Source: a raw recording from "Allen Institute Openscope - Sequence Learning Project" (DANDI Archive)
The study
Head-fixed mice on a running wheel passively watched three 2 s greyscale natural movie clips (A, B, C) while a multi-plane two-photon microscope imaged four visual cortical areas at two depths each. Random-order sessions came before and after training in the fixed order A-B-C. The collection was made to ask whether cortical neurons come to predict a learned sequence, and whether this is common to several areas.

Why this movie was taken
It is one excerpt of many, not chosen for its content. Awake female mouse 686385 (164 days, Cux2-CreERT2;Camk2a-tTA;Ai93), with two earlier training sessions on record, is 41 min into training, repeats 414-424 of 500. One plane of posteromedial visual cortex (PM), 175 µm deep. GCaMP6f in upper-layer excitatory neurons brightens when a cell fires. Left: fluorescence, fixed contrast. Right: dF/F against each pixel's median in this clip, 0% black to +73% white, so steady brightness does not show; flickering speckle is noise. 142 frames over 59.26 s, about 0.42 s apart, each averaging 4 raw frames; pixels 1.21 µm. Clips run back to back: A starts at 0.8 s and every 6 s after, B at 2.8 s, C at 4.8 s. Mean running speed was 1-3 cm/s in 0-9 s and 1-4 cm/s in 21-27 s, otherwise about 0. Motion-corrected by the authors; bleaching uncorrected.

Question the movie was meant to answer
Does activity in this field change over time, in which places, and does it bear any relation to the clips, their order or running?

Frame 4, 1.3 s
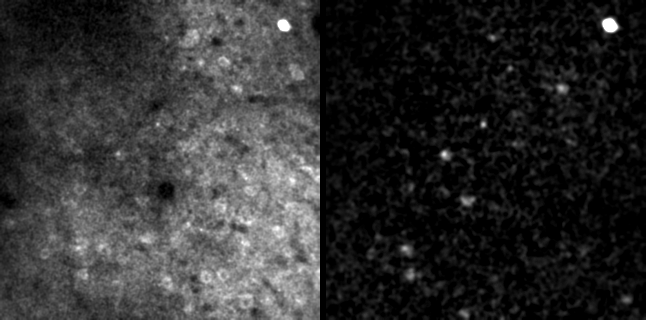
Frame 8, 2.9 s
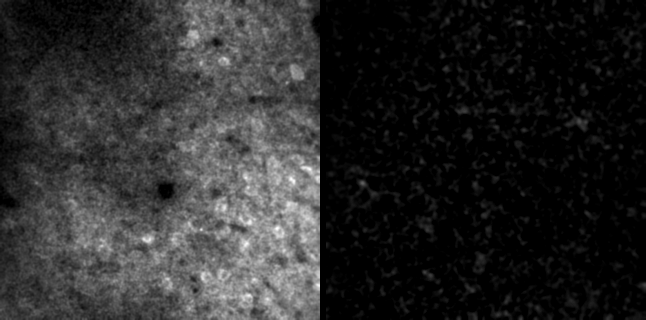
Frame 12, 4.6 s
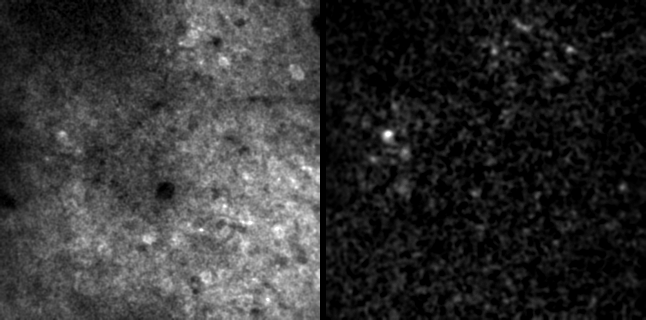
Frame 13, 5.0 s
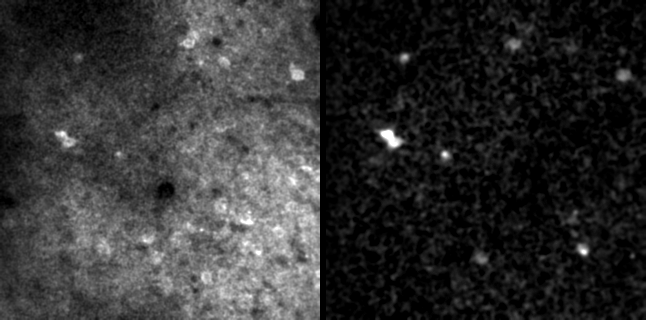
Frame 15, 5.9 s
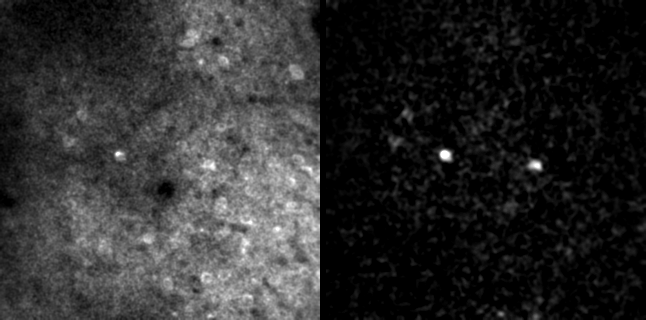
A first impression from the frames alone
A neuron's onset seems locked to the first few tenths of a second after A starts, with little jitter. Seen: frame labels fall at different offsets from each C-to-A switch, and the signal orders by offset. It is silent at 36.6 s (about 0.23 s before), faint at 6.7 s (0.08 s before), beginning to rise at 48.8 s (0.04 s before), bright at 24.8 s (near zero), and intense at 0.8, 42.9 and 18.9 s (0.04 to 0.11 s after). Established: each frame averages about 0.42 s, so a frame labelled just before the switch can contain post-switch firing. Inference: ten cycles act as a vernier and point to one stereotyped onset shortly after the switch. This favours image drive over anticipation, which the individual notes left open.

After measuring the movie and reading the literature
A neuron starts firing just after clip A
One nerve cell in a higher visual area of one mouse lit up within a few tenths of a second of all 25 starts of movie clip A that we examined on three days, with timing that varied by no more than about a tenth of a second, and this included 5 starts in unpredictable order, so the picture rather than expectation appears to trigger it.

The decisive timing test, unaveraged frames against logged onsets, could not be run here. What follows concerns one neuron in posteromedial visual cortex of one mouse, in three one-minute excerpts.

The first reader saw that averaged frames fall at different offsets from each C-to-A switch and act as a vernier. That holds. In the main movie, frames labelled 0.12 s or more before A are at baseline, those at -0.08 and -0.05 s are partly bright (0.32, 0.27), the one at zero reaches 0.74, and later ones approach the display ceiling (seen). Averaging over 0.42 s makes this gradient, and explains why a frame labelled before the switch can be bright. The surrounding tissue stays flat.

The same cell is recognisable on day 161 (fixed order) and day 168 (random order). It responded at 25 of 25 A onsets: 10, 10 and 5. In random order it responded to 5 of 5 A clips, after B, C, C, B and grey, and to 0 of 24 B, C or grey presentations above 5 SD. Expectation built on the 6 s rhythm does not predict this; image drive does. Small exceptions are two B-period bumps in the main movie and a faint plateau in one random-order B.

Across sessions, switch frames order by offset (AUC 0.98, 3 of 154 pairs discordant, permutation p = 0.00005), and earlier frames show no ramp. The jitter estimate is 0.03-0.04 s. Simulations give so low a value in 8% of runs at a true 0.1 s and none at 0.15 s, so jitter is at most about 0.1 s. Two results go against a tighter claim: letting burst length vary gives 0.13 s in the main movie, and separate onsets fit better than a shared one. Two other cells show looser timing, near 0.3 s, but scaling the target down to weak amplitudes partly imitates that.

Absolute latency is open. Fitted onset is 0.21-0.26 or 0.065-0.10 s depending on what a frame label marks, and a long assumed burst with centre labels even gives slightly negative values. The case against anticipation therefore rests on the random-order session, not on the vernier. AM-PM latency of 91 ms in print is compatible.

Amplitude was lower and more variable in random order. Sequence context, drift, depth and arousal cannot be separated.

The record reports none of this, and I found no paper on the dataset. The nearest known result is precise timing with unstable gain in V1 movie responses (PMC8397750). What remains new is one further example in PM: an ordinary, clip-selective visual onset response.

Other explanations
(1) Learned anticipation of A, about 2%: fires at 5 of 5 unpredictable A and 0 of 24 other presentations. The strict timing test (onset before the first image) cannot be run on averaged frames.
(2) Generic switch or luminance response, about 1%: B, C and grey give no reliable onset response. A response to A's first image cannot be separated from one to its early motion.
(3) Image drive plus a sequence-dependent change in gain or timing, about 5%: fixed-order clipped ROI peaks 0.88-1.25 (main) and 1.02-1.13 (day 161), random order 0.19-1.02. The clipping-corrected estimate gives 0.63-1.57, 0.78-1.54 and 0.15-0.71. Day, depth (180 vs 175 um), baseline brightness and arousal are confounded.
(4) Averaging: 4-frame averaging creates the graded brightness around the switch and makes pre-switch labels look active. It does not create low jitter: 0.15-0.2 s would have been seen. Two other cells bracket at about 0.3 s; scaling the target down leaves it mostly at 0.01-0.05 s at 0.4 times, but at 0.3 times it rises to 0.07-0.2 s, so those cells' values are partly inflated by weakness.
(5) Running, movement, focus or excerpting, below 1%: flat surround, responses in still cycles and in two still sessions on other days. Three one-minute excerpts could overstate reliability across 500 repeats.

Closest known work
Nearest: PMC8397750 (opened, passages): mouse V1 L2/3 cells fire in brief episodes in repeated natural movies, precise in time across weeks but unstable in gain. Same: stable timing and changing amplitude in a tracked cell. Differs: V1, GCaMP6s, no A-B-C sequence. Left as new: only one further PM example, with a fixed- versus random-order comparison.
PMC10619982 (opened, passages): LGN/V1/AM-PM movie-fields; AM-PM latency 91 ms. Differs: electrophysiology, one long movie.
PMC8397766 (opened, passages): V1 natural-movie responses drift across sessions; a possible cause of the gain change.
PMC10849505 (opened, passages): after sequence training, L2/3 V1 responses shift to stimulus-locked onsets with little order prediction error. Differs: gratings, V1; we lack naive data.
PMC9981605 (opened, passages): larger gain for unexpected gratings in V1, opposite to the weaker random-order responses here.

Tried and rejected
Free onset and burst duration: partly degenerate (simulated zero jitter returns 0.085 s), but its 0.13 s in the main movie counts against very low jitter and is reported. Shared-onset model: fitted worse than per-event onsets, which could be real jitter near 0.04 s, variable bursts or rounded onsets. Cycle period 6.000 vs 6.005 s: same jitter conclusion. Clipped pixels handled by fitting unsaturated pixels. Two other cells as timing controls: usable only in part because weak. Not runnable here: unaveraged frames, logged onsets, all 500 repeats, same-session random block.

